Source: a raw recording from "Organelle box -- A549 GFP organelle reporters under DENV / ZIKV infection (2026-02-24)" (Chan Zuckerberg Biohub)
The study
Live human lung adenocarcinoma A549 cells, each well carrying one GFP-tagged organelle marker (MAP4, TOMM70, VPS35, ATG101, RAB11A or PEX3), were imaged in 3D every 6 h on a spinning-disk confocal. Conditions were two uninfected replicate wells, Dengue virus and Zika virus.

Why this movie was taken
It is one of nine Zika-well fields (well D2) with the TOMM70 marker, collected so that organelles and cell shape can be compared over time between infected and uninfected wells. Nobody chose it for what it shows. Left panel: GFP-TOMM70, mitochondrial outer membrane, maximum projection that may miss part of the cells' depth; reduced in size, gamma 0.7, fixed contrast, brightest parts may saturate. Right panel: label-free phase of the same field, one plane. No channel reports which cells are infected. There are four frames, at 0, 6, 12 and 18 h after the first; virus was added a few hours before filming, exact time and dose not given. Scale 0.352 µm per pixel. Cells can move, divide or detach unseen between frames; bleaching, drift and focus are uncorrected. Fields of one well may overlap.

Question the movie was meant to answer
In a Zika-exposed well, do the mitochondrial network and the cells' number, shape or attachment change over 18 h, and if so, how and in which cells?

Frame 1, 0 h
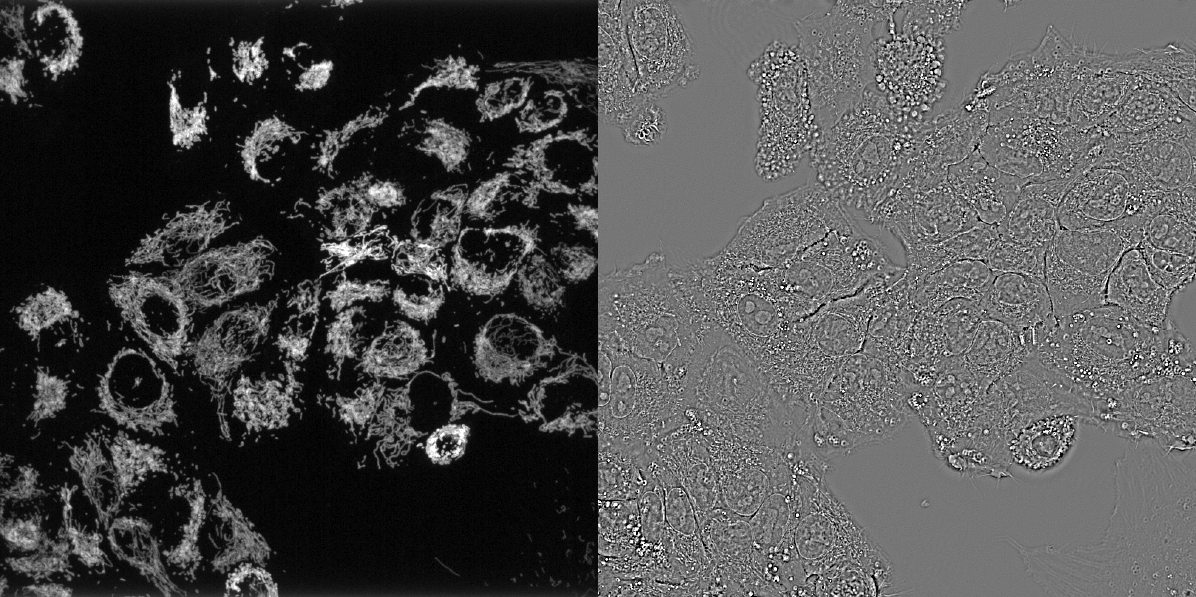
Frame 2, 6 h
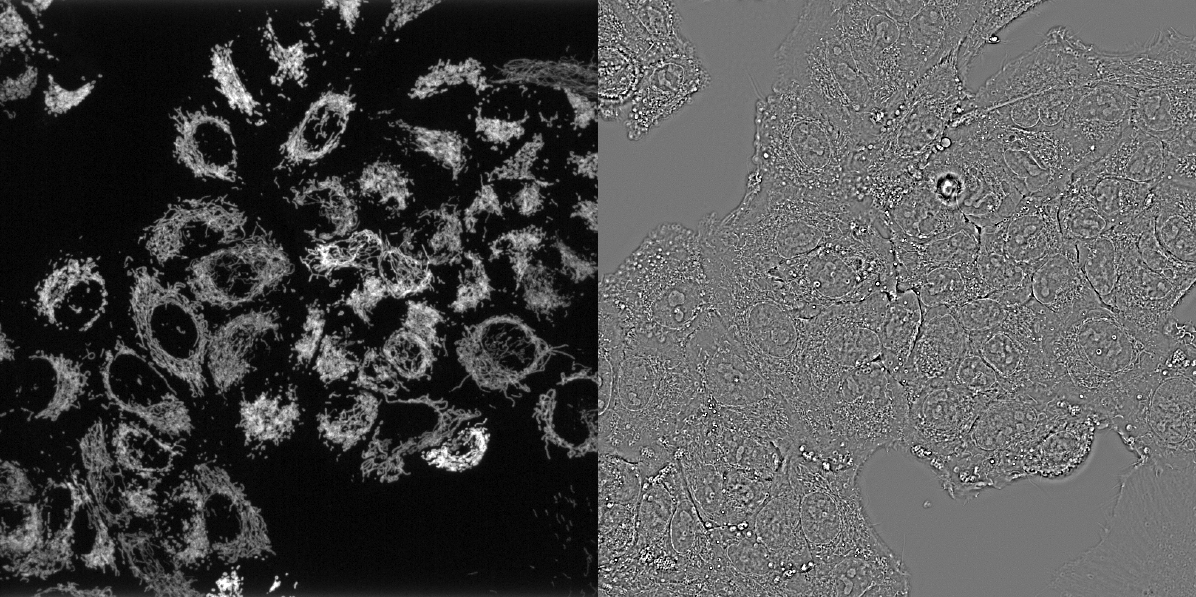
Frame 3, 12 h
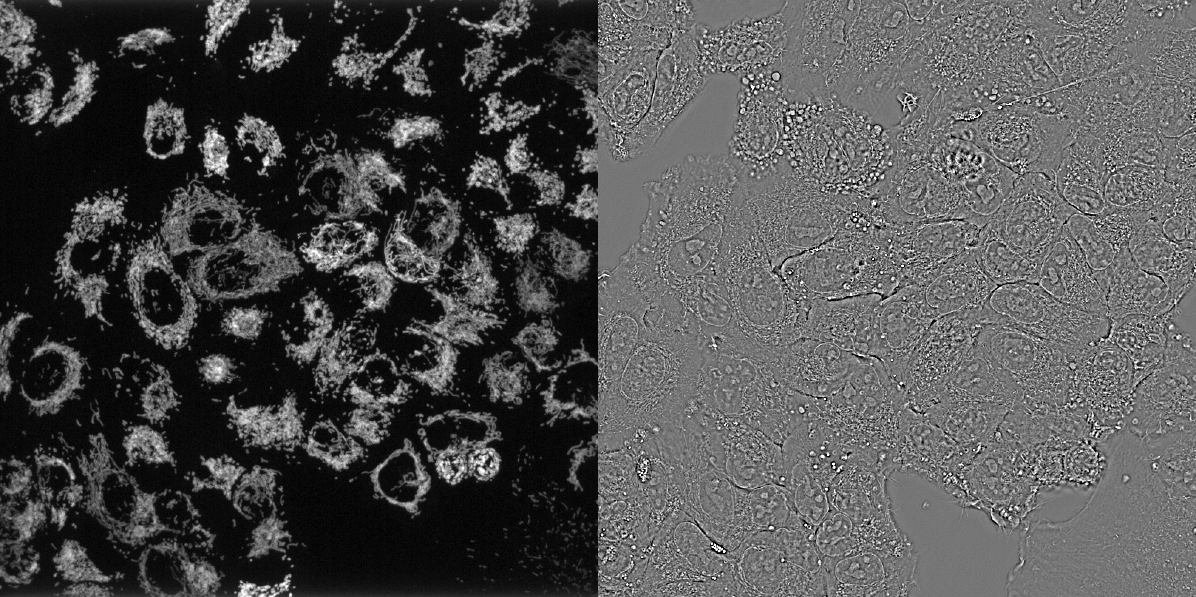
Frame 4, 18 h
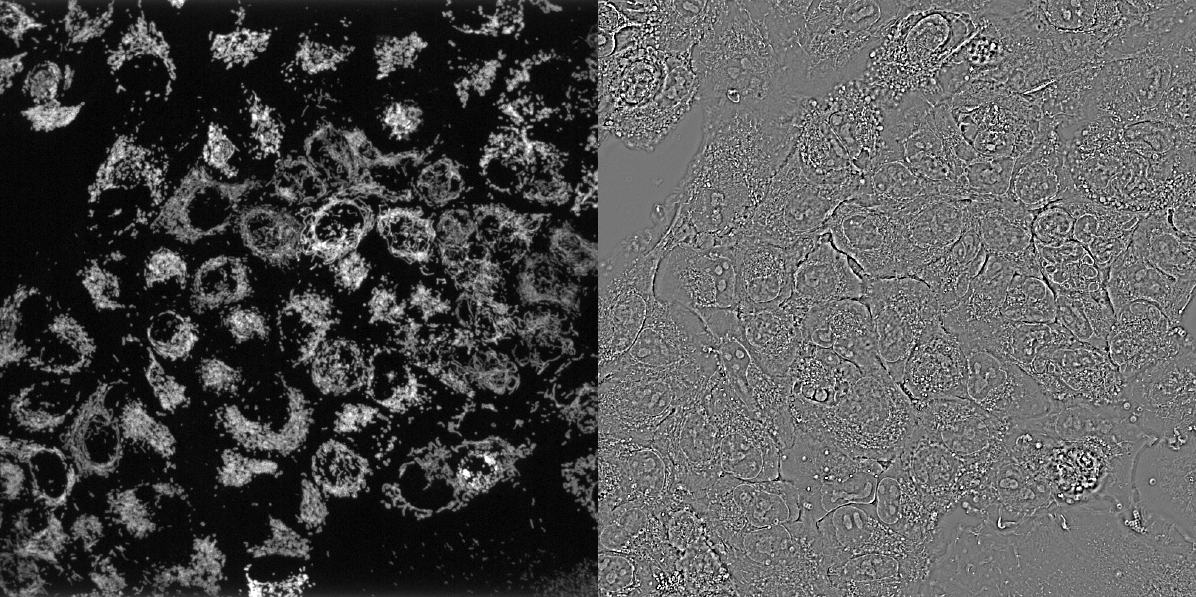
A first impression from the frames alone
Mitochondria gathered in a compact disc beside the nucleus, followed by large vacuoles at the same place. At 12 h two small, similar TOMM70 discs occupy the place of a tubule-rich mass, the lower one on a granular juxtanuclear patch. At 18 h a cell carrying such a disc has large vacuoles. Established: flaviviruses build ER-derived replication membranes on one side of the nucleus, and Zika can cause ER-derived vacuoles. Inference: mitochondria may be displaced or captured by a forming juxtanuclear compartment before vacuolation, making mitochondrial gathering an early per-cell sign. Compact G1 daughters, stress or engulfed debris would fit too. One cell and two time points make this a candidate only.

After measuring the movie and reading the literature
Two compact mitochondrial discs, probably sister cells
In a Zika-exposed well, one cell's spread-out mitochondria were replaced within 6 h by two small round clusters, probably in its two daughter cells, and 6 h later a few bubble-like bodies lay beside one of them; similar clusters were as common in uninfected wells and only this one was followed by such bodies.

Two tests that the viral reading needs cannot be run: nothing marks infection, ER or lysosomes, and the 6 h gaps hide any division.

What is seen is one site. A cell with long mitochondrial tubules at 6 h is replaced at 12 h by two compact TOMM70 discs of 144 and 106 µm², each on a granular patch beside an apparently indented nucleus, with a cell border between them. At 18 h both masses remain, and a few round, dark-rimmed bodies lie along the lower one's edge. The upper one shows none.

The best reading is division into two daughters, from place, pairing and 84% of the signal; this is inferred, and the 84% has no null. Mitochondria are known to contract in mitosis. An uninfected field shows what look like sister cells with compact masses, picked by eye, but automatically found close pairs are rare in all wells (2 in 12 Zika frames, 1 in 12 uninfected).

Discs are not a Zika feature here: 26 of 543 masses in three Zika fields and 32 of 568 in three uninfected fields (p 0.59). Cells recur across frames and there is one Zika and two control wells, so p values are nominal.

One measurement went the other way. Following every screened disc one frame on, ring-like bright bodies nearby increased for 4 of 17 Zika discs and 0 of 21 uninfected discs (p 0.03), and texture rose in 3 of 17 against 0 of 21. Zika masses that are not discs also gained rings (45 of 275, against 28 of 287 uninfected), so the gain is not shown to belong to discs. Looking at the flagged cases, only the target keeps its disc and gains vacuoles; the others show displaced cells, borders or droplets. A general Zika-well rise in phase texture at 18 h is possible, but focus and contrast are uncontrolled.

Image processing could contribute. The maximum projection flattens depth, so a tall, narrow mitochondrial pile in a rounded daughter looks like a bright disc, and mitochondria outside the projected range would be missed. Phase is one plane of a reconstruction, so dark rims can come from droplets, debris or a neighbour above. Gamma was inverted for signals, but clipping was not recoverable.

A viral account stays open: in A549, Zika vesicles gather as an aggresome at the microtubule-organising centre, and mitochondria condense there in West Nile infection; Zika ER compartments span 50-300 µm²; Zika can cause ER-derived vacuoles. What would be new is only the order, compaction before vacuolation, and it rests on one disc. A Zika reporter with TOMM70 at short intervals, scored blind, would decide.

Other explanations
1. Zika replication compartment or aggresome gathering mitochondria, then vacuolation (about 20%). For: granular juxtanuclear patch, apparently indented nucleus, right cell line, printed precedent, and the 4 of 17 against 0 of 21 ring rise. Against: no excess of discs; the sister did not vacuolate; non-disc masses in Zika fields rise too.
2. No division: a neighbour moved in or the cell left between frames, with bodies that are droplets or engulfed debris (about 15%). For: 6 h gaps; ring-like bodies of equal or higher score in all wells (target score 78, about 324th of all hits). Against: location and signal match the old mass.
3. Crowding or general stress (about 5%). For: masses per field rise in every well. Against: does not explain the paired onset.

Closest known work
Nearest: PMC13288479 (opened). WNV and ZIKV in A549 and neural progenitors: replication vesicles cluster on one side of the nucleus at the MTOC as an aggresome, and in WNV-infected A549 most mitochondria condensed there by 30 hpi. Same: cell line, juxtanuclear gathering. Differs: fixed cells; mitochondria shown for WNV and not for ZIKV in the passages read; no disc-to-vacuole sequence in those passages. Left as new: only that unproven sequence in one live cell.
PMC10754076 (opened): live ZIKV ER converging into perinuclear compartments of 50-300 µm²; the discs fit that range but the marker is ER.
PMC6971992 (opened): review citing Monel 2017 (not opened) for extensive ER-derived vacuoles and paraptosis-like death in ZIKV cells; here a few bodies, no death.
PMC8301041 (opened): mitochondria contract to a small volume from metaphase to telophase; perinuclear Tom20 gradient after division; Vero cells.
PMC4538849 (opened): mitochondria spread outward at the end of mitosis, and stay clumped at the nucleus without Miro or Cenp-F.
PMC8699624 (abstract opening only): toroidal ZIKV viroplasm organised by microtubules.

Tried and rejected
Vacuole counting by ring detector: hundreds of hits per frame in all wells.
One-threshold disc screen: too few hits; replaced by three thresholds.
Hand-picked follow-up of 10 Zika and 10 uninfected discs: replaced by all screened discs.
Disc persistence within 30 px: 1 of 17 Zika, 3 of 21 uninfected; the screen is strict and drops the upper disc, which is visible.
Late coarse phase patches: 21, 23, 23 in Zika fields against 10, 1, 10 in uninfected at 18 h, a different claim; one Zika well, focus and contrast uncontrolled.
Tracking the division: impossible at 6 h spacing.
Dengue fields: five-movie limit spent on Zika and uninfected.

